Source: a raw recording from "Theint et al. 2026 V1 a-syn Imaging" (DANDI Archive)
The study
Lewy body dementias involve alpha-synuclein aggregates in cortical neurons and impaired visual perception. Thy1-jRGECO1a mice were injected in primary visual cortex (V1) with alpha-synuclein pre-formed fibrils, which seed aggregates, or a control solution, then imaged awake through a cranial window over the following months.

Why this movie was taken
It is one of many recordings made to compare spontaneous and visually evoked neuronal activity between treatments. Mouse 432, awake and head-fixed before a black screen, 4 months after injection; V1, 200 µm deep. The file does not say which injection it received. Left panel: fluorescence of the red calcium indicator jRGECO1a, which brightens in neurons and their processes when they fire; it does not report aggregates. Right panel: same field, rise above each pixel's 30th percentile in this clip (black 0%, white +95%); faint flickering grain is photon noise. Excerpt of a 3000-frame, 10 Hz recording: 0 to 59.6 s, 150 frames 0.4 s apart, each averaging 4 raw frames, aligned and smoothed. Pixels 1.1 µm. Single plane; motion in depth and bleaching uncorrected. No stimulus events. Not selected for content; may be uneventful.

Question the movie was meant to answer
Without a visual stimulus, which cells change in fluorescence, when, how often and how strongly, and are any changes shared across the field?

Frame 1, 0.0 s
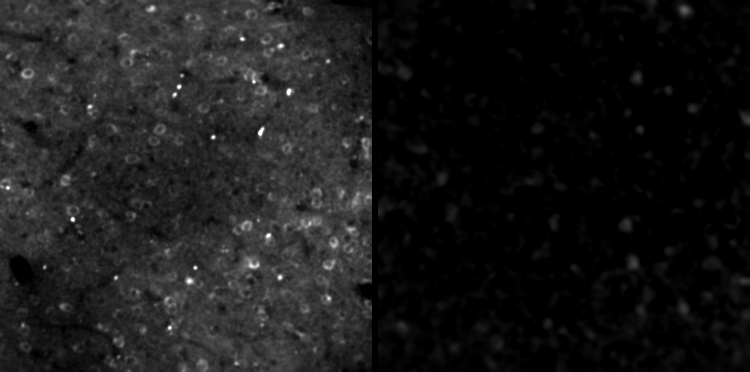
This is layer 2/3 of awake mouse V1, where pyramidal neurons integrate visual input with local and long-range signals and keep firing, usually sparsely, without a stimulus. The Thy1 promoter drives jRGECO1a mainly in excitatory neurons. Their somata appear as rings because the indicator fills the cytoplasm and is largely excluded from the nucleus, while the hazy background between them is neuropil, the dendrites and axons of many cells. Dark streaks and ovals are probably blood vessels, which lack indicator or shadow the tissue beneath them. The compact, very bright spots could be indicator accumulated in lysosomes, as known for jRGECO1a, or autofluorescent lipofuscin; they cannot be read as alpha-synuclein aggregates.

When a neuron spikes, voltage-gated channels admit calcium, jRGECO1a binds it and brightens, then fades over hundreds of milliseconds as calcium is cleared. The recording asks how often each cell does this spontaneously, and whether neighbours or the neuropil rise together, as in other studies when arousal or locomotion changes.

At this moment the network is quiet. Only scattered soma-sized patches sit faintly above their own baseline, consistent with weak or decaying calcium signals in a few cells, and the neuropil shows no shared rise. A bright ring alone may mean high expression rather than firing.

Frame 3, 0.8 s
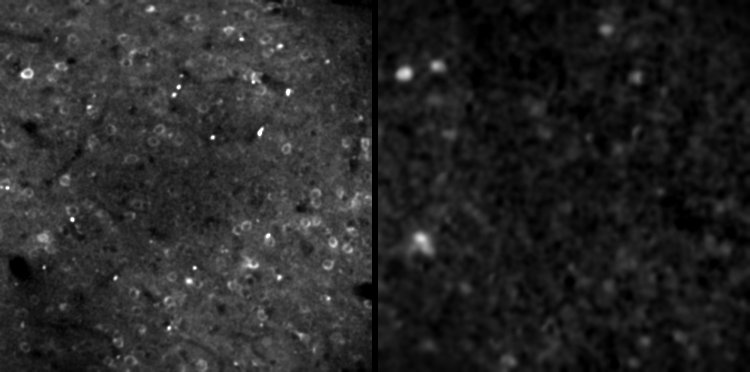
A few neurons have now fired, each on its own schedule, as expected for sparse spontaneous activity in layer 2/3. Two neighbouring somata near one edge began to rise at 0.4 s. By 0.8 s one of them is among the strongest signals in the field, probably because further spikes added calcium before the first load was cleared. Another cell, nearer the centre, was bright at 0.4 s and is almost back to baseline now, a brief transient that suggests only one or a few spikes. A fourth signal, near the large dark oval that is probably a vessel, appeared only in the last 0.4 s. Its blurred, elongated shape could be a soma with a proximal dendrite, or two adjacent cells.

The paired rise might reflect shared input, but one coincidence cannot show that. The neuropil between cells has also risen by about a tenth since 0.0 s, everywhere in the field and most on the large-vessel side. The compact bright spots and vessel outlines are unchanged, so a shared rise in the calcium of many fine axons and dendrites explains it better than a shift in depth.

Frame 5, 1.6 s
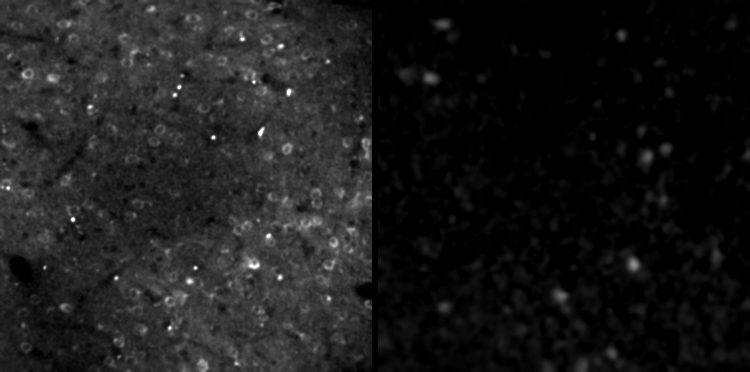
The early active cells have gone quiet and others have replaced them, so spontaneous firing is passing among scattered neurons. The original pair and the elongated signal beside the vessel fall close to baseline by 1.2 s, probably because spiking stopped and calcium was cleared. In other Thy1-jRGECO1a mice the signal halves within 0.11 to 0.18 s of a visual response (PMC6181368), so so steep a loss within 0.4 s needs no movement of the tissue.

Between that pair, a third soma is faint at 1.2 s and clearer at 1.6 s. In the lower half, one cell is already up at 1.2 s and is weaker at 1.6 s, while a bright ring nearby and two adjacent somata on the same side strengthen by 1.6 s. Their staggered onsets give no evidence of a common burst.

The neuropil's lift persists at 1.2 s and is gone by 1.6 s, in every part of the field. So the shared rise outlasts the first somatic transients and ends while new cells start, as expected if neuropil pools many processes whose cell bodies are mostly out of the plane. Bright spots and vessel shadows keep their contrast throughout, so a depth shift is not needed to explain the fall.

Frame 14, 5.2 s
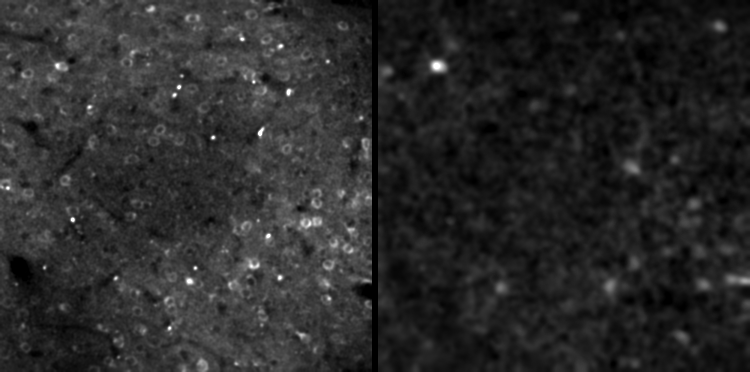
Firing keeps passing among scattered layer 2/3 neurons, but some now rise in small groups. At 2.4 s several upper-half somata are strong at once, and at 3.6 s two near the upper edge fire while the neuropil around them rises more than elsewhere, so local input probably recruited neighbours and fine processes together. Two touching somata are up together from 2.8 to 3.2 s and nearly gone by 4.0 s, and a second pair is strong at 4.8 s and weak by 5.2 s. Shared input could drive each pair, although spillover from one cell could also make neighbours appear to change together.

Other cells act alone. A soma near the lower edge is strong from 3.6 to 4.4 s, weaker at 4.8 s and lost by 5.2 s, as expected if calcium is cleared after a burst. A soma in the upper corner, quiet at 4.0 s, is bright at both 4.8 and 5.2 s, probably through repeated spikes.

At 5.2 s the neuropil lifts by about a tenth across the whole field, probably because many axons and dendrites became active together. A bright streak beside the edge vessel appears at the same moment; it could be an active process or a slightly displaced vessel edge.

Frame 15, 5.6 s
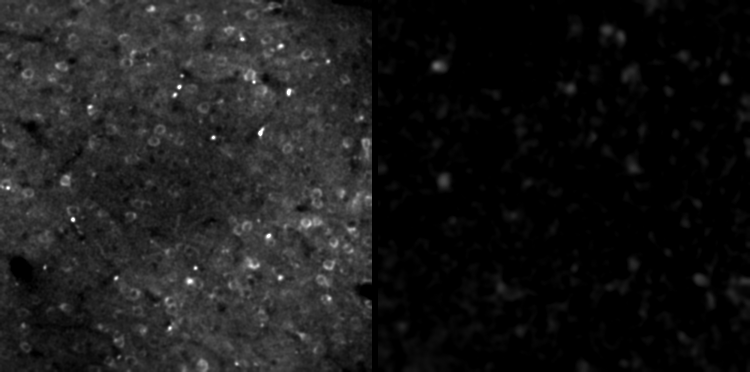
The shared neuropil lift has collapsed within 0.4 s, by about 12% across the whole field, most probably because synchronous input to the local circuit stopped and calcium was cleared. In other Thy1-jRGECO1a mice the signal halves in 0.11 to 0.18 s (PMC6181368), fast enough for this. Neuropil now sits slightly below its baseline, but that baseline is a 30th percentile of the clip, so the quietest moments must lie beneath it. The compact bright spots and vessel shadows keep their contrast, which argues against the plane having moved to different tissue. Some soma rings have faded, as expected if those cells stopped firing, because jRGECO1a without calcium is dim.

The strong soma in the upper corner has dropped steeply but remains above baseline, consistent with calcium clearing. Another soma on the same side, lower down, has newly brightened, and a few weak patches appear near the top. These could be new spikes in single cells, but they are too few and too weak to call a coordinated event.

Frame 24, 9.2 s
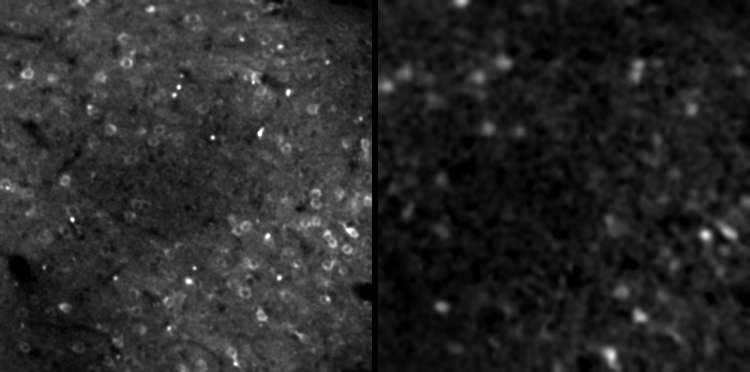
Spontaneous firing continues in scattered neurons, and one soma at the field's edge gives a clear transient. It is up at 6.4 s, peaks at 6.8 s, fades by 7.2 s and is lost by 8.0 s, as expected for a short spike burst followed by calcium clearance. A soma at the lower edge follows a different schedule, still strong at 7.2 s and gone by 8.0 s. In the upper half, another cell is strong at 8.8 s and weaker at 9.2 s even though its surroundings brighten, so it was decaying on its own.

Around 8.0 to 8.4 s the circuit is nearly silent, with neuropil at its low and hardly any soma raised. By 9.2 s about twenty sites and the neuropil in every part of the field are up together, which is most simply a shared rise in activity. In other V1 recordings neuropil fluctuations are coherent over at least 200 µm and depend on brain state (PMC5519560). Brief arousal could drive this one, but neither running nor pupil was recorded.

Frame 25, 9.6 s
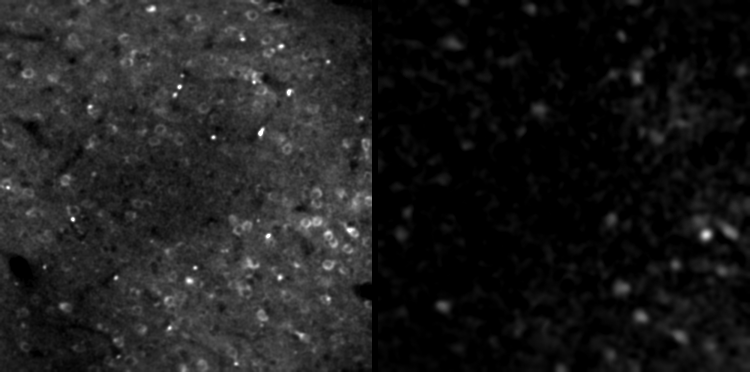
The rise shared by many somata and the neuropil has collapsed within 0.4 s, most plausibly because a brief shared drive ended. At least five somata scattered across the upper half on one side lose their signal together, and the neuropil falls by about a tenth nearly everywhere. With an indicator that halves in under 0.2 s in this mouse line (PMC6181368), calcium clearance alone can be this quick. The tissue shifts slightly sideways at this moment, which may exaggerate single cells, but the bright spots keep nearly the same contrast, so the plane has probably not moved far.

The loss is uneven: on the opposite side, the neuropil keeps a weak lift and one soma in the cell cluster stays as strong as before, with two below it still raised. Continued spiking in those cells, and continued input to that side, would explain their persistence. A soma at the lower edge drops sharply, as expected if its burst ended with the others.

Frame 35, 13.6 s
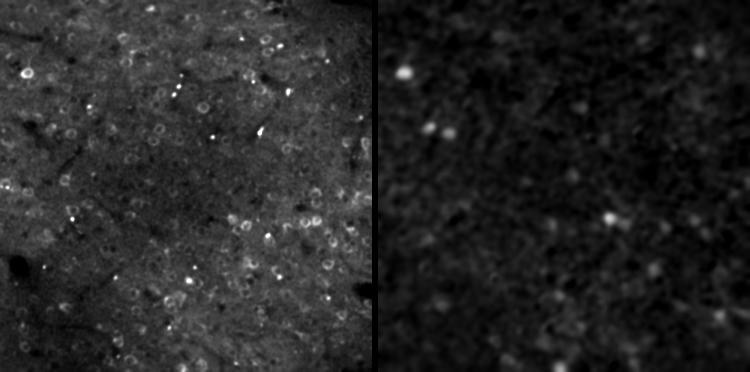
Scattered layer 2/3 neurons keep firing on top of field-wide swings in activity. The strong soma in the side cluster fades stepwise from 9.6 to 10.8 s and is lost by 11.6 s, weakening even as the neuropil around it lifts, so its calcium was being cleared after sustained firing. A larger soma nearby strengthens at 10.8 s as the background falls, which also favours its own spiking.

At 12.4 to 12.8 s nearly the whole field sits at its lowest, with almost no soma raised and the tissue pattern unchanged, so the circuit has briefly fallen quiet. Within that lull, a soma cut by the lower edge brightens sharply at 12.8 s and stays raised at 13.6 s, so it probably fired. From 13.2 s the neuropil rebounds by more than a tenth and about ten sites rise with it. A soma in an upper corner, briefly raised at 11.2 s too, is among the strongest at 13.2 and 13.6 s, as expected for repeated bursts. One of two adjacent mid-field cells also rises, as does a pair below the corner soma. The sequence of lull, rebound and grouped firing suggests a shared drive that many cells joined at slightly different times.

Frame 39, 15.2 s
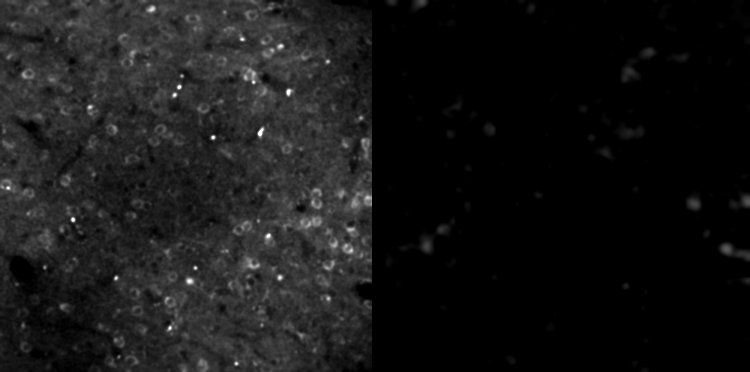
Layer 2/3 neurons fire together near 14.0 s in the clearest local event so far. An upper-half soma, two somata on the opposite side and an adjacent pair near the large vessel brighten at once, and most are weak or gone by 0.4 s later. The neuropil on the large-vessel side reaches up to about 30% above baseline, while on the far side it rises by only about 6%. Dense local input to one patch of cortex would raise its axons, dendrites and several of its cells together in this way. A small local displacement cannot be excluded, but the bright spots there change little. A line leading from one of these somata is probably an active dendrite.

The corner soma weakens at 14.0 s as its calcium clears. A top-edge soma peaks at 14.4 s. In the side cluster, one soma peaks at 14.8 s as the background falls and stays raised at 15.2 s, so it probably fired on its own. By 15.2 s the neuropil is 7% below baseline in every part of the field and few cells are raised. The tissue pattern is unchanged, so the shared activity has most probably ended.

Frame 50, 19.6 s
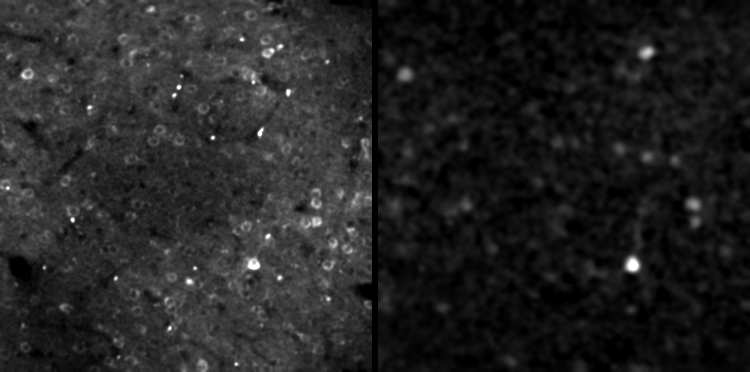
The network first passes through about two seconds of near silence, then strong single-cell bursts resume. From 16.0 to 17.6 s the neuropil stays at or below baseline and only a handful of weak sites are raised, as expected if the shared input to this patch had dropped.

From 18.0 s an upper-half soma fires and stays raised to 19.6 s. It reaches the top of the scale at 18.4 s while the neuropil is still low, so this is its own spiking and not a shared swing. The corner cell and a soma near the opposite edge join by 18.8 s; the edge soma is lost by 19.6 s, whereas the corner cell stays up. At 19.6 s a lower-half neuron, near baseline at 18.8 s, fills in to the top of the scale, about +85% over the whole soma. Closely spaced spikes probably loaded calcium faster than it was cleared. A faint line leading from it could be a dendrite filled by back-propagating spikes. Two side-cluster somata are stronger at 19.6 s.

The neuropil rises steadily from 18.8 s by about 5% as more cells fire, so population activity is recovering along with these bursts.

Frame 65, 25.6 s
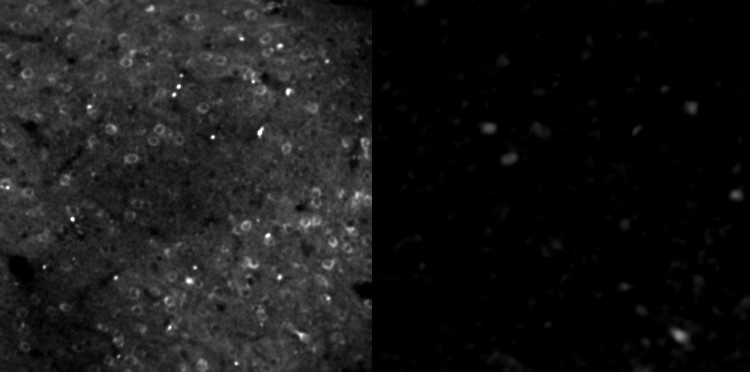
Strong firing now passes between layer 2/3 neurons in turn. The lower-half cell that fired at 19.6 s is near baseline by 20.4 s with its ring still visible, so its calcium was cleared within about a second. A mid-field soma flares at 20.0 s, and the corner cell reaches its peak at 20.4 s, ending nearly three seconds of raised calcium by about 22 s. A soma at the lower edge then holds far above the top of the scale, up to about +170%, from 20.8 to 21.6 s and is almost gone by 22.4 s, suggesting a longer burst. A soma on the vessel side peaks at 21.6 s, and an adjacent upper-half pair at 22.0 s, both cells together and still up at 22.4 s.

At 23.6 s several mid-field somata rise over neuropil lifted by about 6%, two of them joined by a faint curved line that could be a dendrite. Shared input is the simplest reading, because the somata and neuropil then subside together, and by 25.6 s the field is quiet and below baseline. A spindle-shaped cell near the lower edge, raised at 21.6 to 22.4 s and lost at 23.6 to 24.8 s, returns at 25.6 s against that quiet background, so it probably fired again independently.

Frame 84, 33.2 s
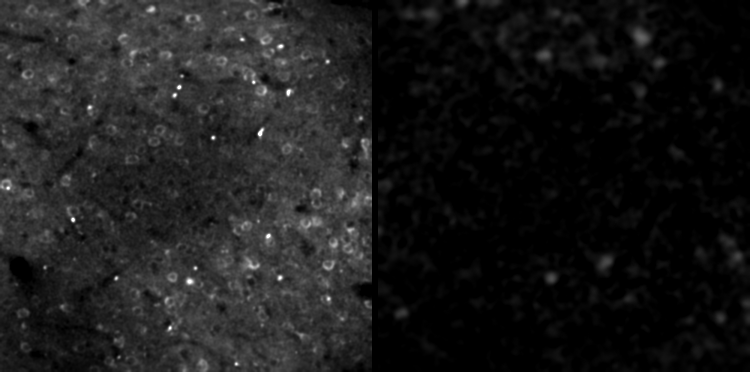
One layer 2/3 neuron in the upper half fires again, twice: the same cell that burst at 14.0 s and from 18.0 to 19.6 s. Its soma is strong at 26.8 s over dark neuropil, near baseline from 28.0 to 30.8 s, and at the top of the scale at 32.0 s with its ring filled in. By 33.2 s it is so dim that its ring is hard to see, as expected for calcium-free jRGECO1a, while the soma touching it stays raised. That different timing makes spillover alone unlikely for the neighbour. The corner cell also bursts again at 31.2 s.

Other bursts are single: a mid-field soma at 28.0 s and a top-edge soma at 29.6 s, each lost by about a second later.

The population rises in two steps. The field is nearly silent at 26.0 to 26.8 s, then at 27.2 s the neuropil jumps by about 8% and some eighteen sites are raised; at 31.2 s a similar jump comes with seventeen. Between these, the weak lift favours the lower half (28.0 s), then the upper (29.6 s). With vessel shadows and bright spots unchanged, changing local input explains this better than tilt, and the somata join a shared fluctuation without firing as one.

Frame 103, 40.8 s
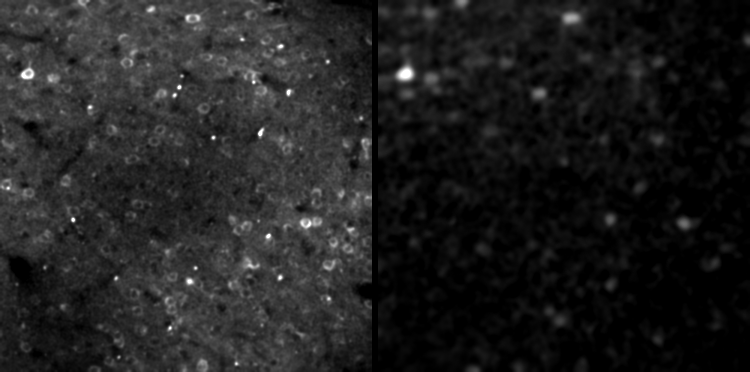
Layer 2/3 neurons now give repeated bursts. A soma on the large-vessel side reaches the top of the scale at 34.4 s, falls almost to baseline at 35.6 s and is strong again, though weaker, at 36.4 to 36.8 s. The dip comes while neuropil is lifted and the recovery as it falls, so calcium clearance followed by renewed spiking is the likely cause.

The corner cell begins to rise at 35.6 s, reaches the top of the scale at 36.0 s and is quiet again by 36.8 s. It then bursts at 39.6 to 40.0 s, falls to about a quarter above baseline at 40.4 s and is back at the top by 40.8 s. So this is renewed firing on a partly cleared calcium load and not one plateau.

At 38.4 s the neuropil is at a low and almost no soma is raised. It rebounds by about a tenth at 39.2 s, and the corner cell, a mid-field soma, a side-cluster soma and a top-edge soma fire within the next 0.4 s. Shared input could start them together, but they part afterwards: the mid-field signal is lost by 40.8 s, the side-cluster soma peaks at 40.4 s and fades, and the top-edge one persists.

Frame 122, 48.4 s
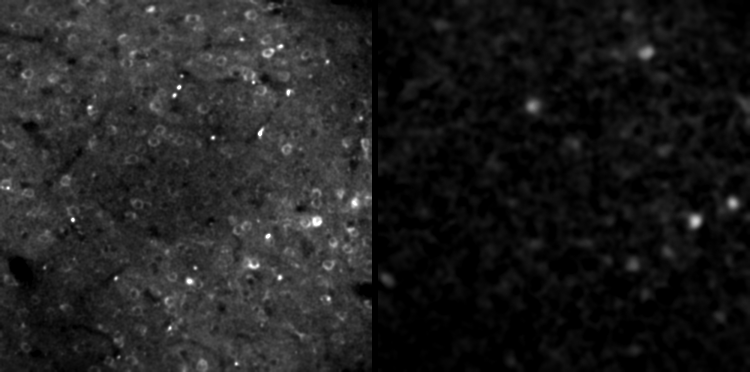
Two touching layer 2/3 neurons in the side cluster fire on different schedules. One, strong at 40.4 s, is fading at 40.8 s; its neighbour then dominates at 42.0 s, the first rises again at 42.4 s, and both are near baseline by about 43.6 s. The first is weakly up at 47.2 s and the neighbour fills in at 48.0 to 48.4 s. Because the leader changes, spillover cannot explain both. The corner cell peaks at 41.2 s, when neuropil across the upper half is raised far more than below, and is back to baseline by 43.2 s.

At 43.6 s an upper-half neuron with a thick process fills in completely and has faded by 44.0 s, probably a brief, strong burst that also loaded its dendrite.

The main population event comes at 45.6 s. A row of upper somata fires together, including the repeatedly active upper-half soma, which peaks here, and the neuropil rises by up to about 20% in the upper half but hardly at all in part of the lower. At 46.0 s a group on the large-vessel side joins, and by 47.2 s nearly all have faded. Shared input spreading or shifting between patches would explain this; the bright spots stay nearly constant, so tilt is unlikely to be the main cause.

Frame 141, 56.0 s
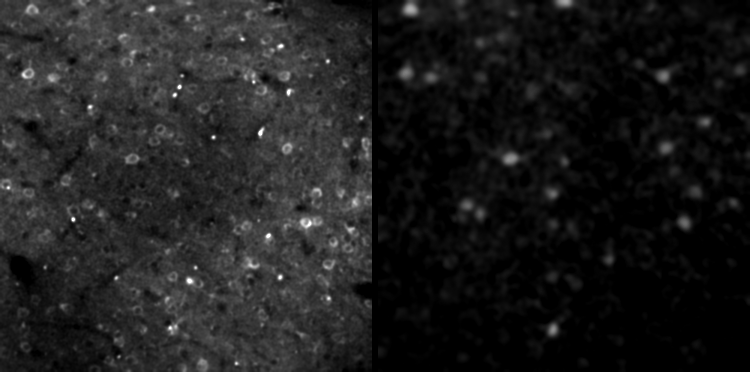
Layer 2/3 neurons mostly fire one after another here, ending with a group of scattered cells that rise together. The side-cluster pair is near baseline by 49.6 s, as expected if its calcium was cleared, while an upper-half soma reaches the top of the scale. Another soma, nearer the middle, flares at 50.0 s. At 50.8 s the neuropil falls to its lowest point of the clip, about 8% below baseline, in every part of the field and with the tissue pattern unchanged, so activity has probably dropped everywhere. An edge soma and an upper-half soma that fired at 50.4 s are still fading through that lull. The edge cell's neighbour peaks at 51.6 s and is still raised at 52.0 s as the first fades, which argues against simple spillover.

At 53.6 s another upper-half soma hits the top of the scale and stays there to 54.4 s, leaving a faint remnant at 54.8 s, a burst of about a second followed by decay. The neuropil peaks with it, most on the large-vessel side.

At 56.0 s a dozen or more somata rise moderately together, among them a mid-field cell with faint lines on either side that could be dendrites. Shared input is likely, strongest in the upper half where neuropil also lifts, although the cells differ in strength and later course cannot be judged from one moment.

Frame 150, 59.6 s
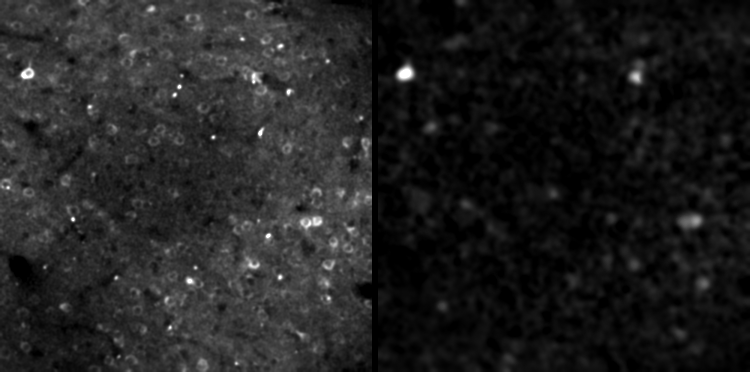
Layer 2/3 neurons end the clip firing in turn, after the broadest shared rise of the minute. The group raised at 56.0 s changes membership: a top-edge soma and another near the upper corner strengthen, the mid-field cell peaks at 56.4 s and fades, and new cells join. By 56.8 s about twenty sites are up while neuropil has lifted by about 8% across the field, so many cells share this fluctuation without firing in step. The mid-field cell's ring is hard to find by 59.6 s, as expected when calcium-free jRGECO1a is dim.

The touching side-cluster neurons again separate in time: one is raised at 56.0 s, its neighbour reaches the top of the scale at 57.2 s as the neuropil falls, the first fires alone at 58.8 s, and both are up at 59.6 s. An upper-half soma peaks at 57.6 s and fades by 58.4 s; it had also fired at 31.2 s, so it is a recurrently active cell.

The corner cell, near baseline from 57.2 to 58.8 s, rises at 59.2 s and is at the top of the scale at 59.6 s, the latest of at least ten separate rises by this one neuron. Single-cell bursts are therefore staggered, but they ride on rises and falls of activity shared across the field.

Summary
Layer 2/3 pyramidal neurons in awake V1 integrate local and long-range inputs and can spike without a visual stimulus. Spikes admit calcium, jRGECO1a brightens, and the signal fades as calcium is cleared.

Here, scattered neurons fired mostly in turn. Large bursts included an upper-half soma at 18.4 s, a lower-half soma at 19.6 s, back near baseline by 20.4 s, and a lower-edge soma from 20.8 to 21.6 s, up to about +170%. One corner neuron was by far the most active, with at least ten rises (for example 0.8, 13.6, 20.4, 31.2, 36.0, 41.2 and 59.6 s). The upper-half cell fired at 14.0, 18.4, 26.8, 32.0 and 45.6 s. Two touching neurons repeatedly peaked at different times after 40 s.

Neuropil rose and fell together across the field by up to about 12% within 0.4 s (for example 5.2–5.6 and 9.2–9.6 s). More somata were raised when neuropil was high: about twelve sites per frame at its peaks, fewer than three at its lows. Compact bright spots kept their contrast through these swings and inactive tissue kept its pattern, so shared neural activity explains them better than depth motion, though small movements remain. Two events were regional: the large-vessel side at 14.0 s and the upper half at 45.6 s.

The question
Largely answered for this minute. About 160 mostly soma-sized sites rose by at least 40% above their surroundings; about half did so only once, the corner cell most often. Most clear rises last 0.8 s or less and a few last longer. The strongest exceed the top of the scale, reaching about +100 to +170%. Changes are shared: the number of raised sites follows the neuropil (correlation 0.71), with both low at 12.4, 17.2, 26.0 and 50.8 s and both high at 9.2, 27.2 and 56.8 s. Yet individual cells join only some rises and differ in timing, so this is common modulation and not synchronous bursting. Its cause is unknown, since running and pupil were not recorded. True firing rates cannot be given without knowing how fluorescence relates to spikes. Nothing here can be attributed to alpha-synuclein, since the treatment is unknown.

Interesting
1. Two touching side-cluster neurons peak separately (40.4, 42.0, 48.0, 57.2, 58.8 s) and their signals are almost uncorrelated over the minute, although both are raised at 59.6 s. They may receive different inputs, or share input while local inhibition staggers their firing. Separate activity is well supported; the mechanism is a guess. Cross-correlating the full recording, then paired recordings, would test it.

2. One corner neuron bursts at least ten times while half of the active sites rise once. This may reflect intrinsic excitability, stronger recurrent input or, in a diseased circuit, hyperactivity. The contrast is clear; its cause is not. Following the cell through the full recording and across sessions, with later staining at its position, would separate these.

3. The neuropil swings together across the field, within 0.4 s, and cells fire more when it is high. In other V1 recordings neuropil is coherent over at least 200 µm and depends on brain state (PMC5519560), so arousal or shared long-range input may drive it. The coupling is well supported; the driver is a guess. Running, pupil and a second, calcium-insensitive channel would test arousal and rule out residual motion.

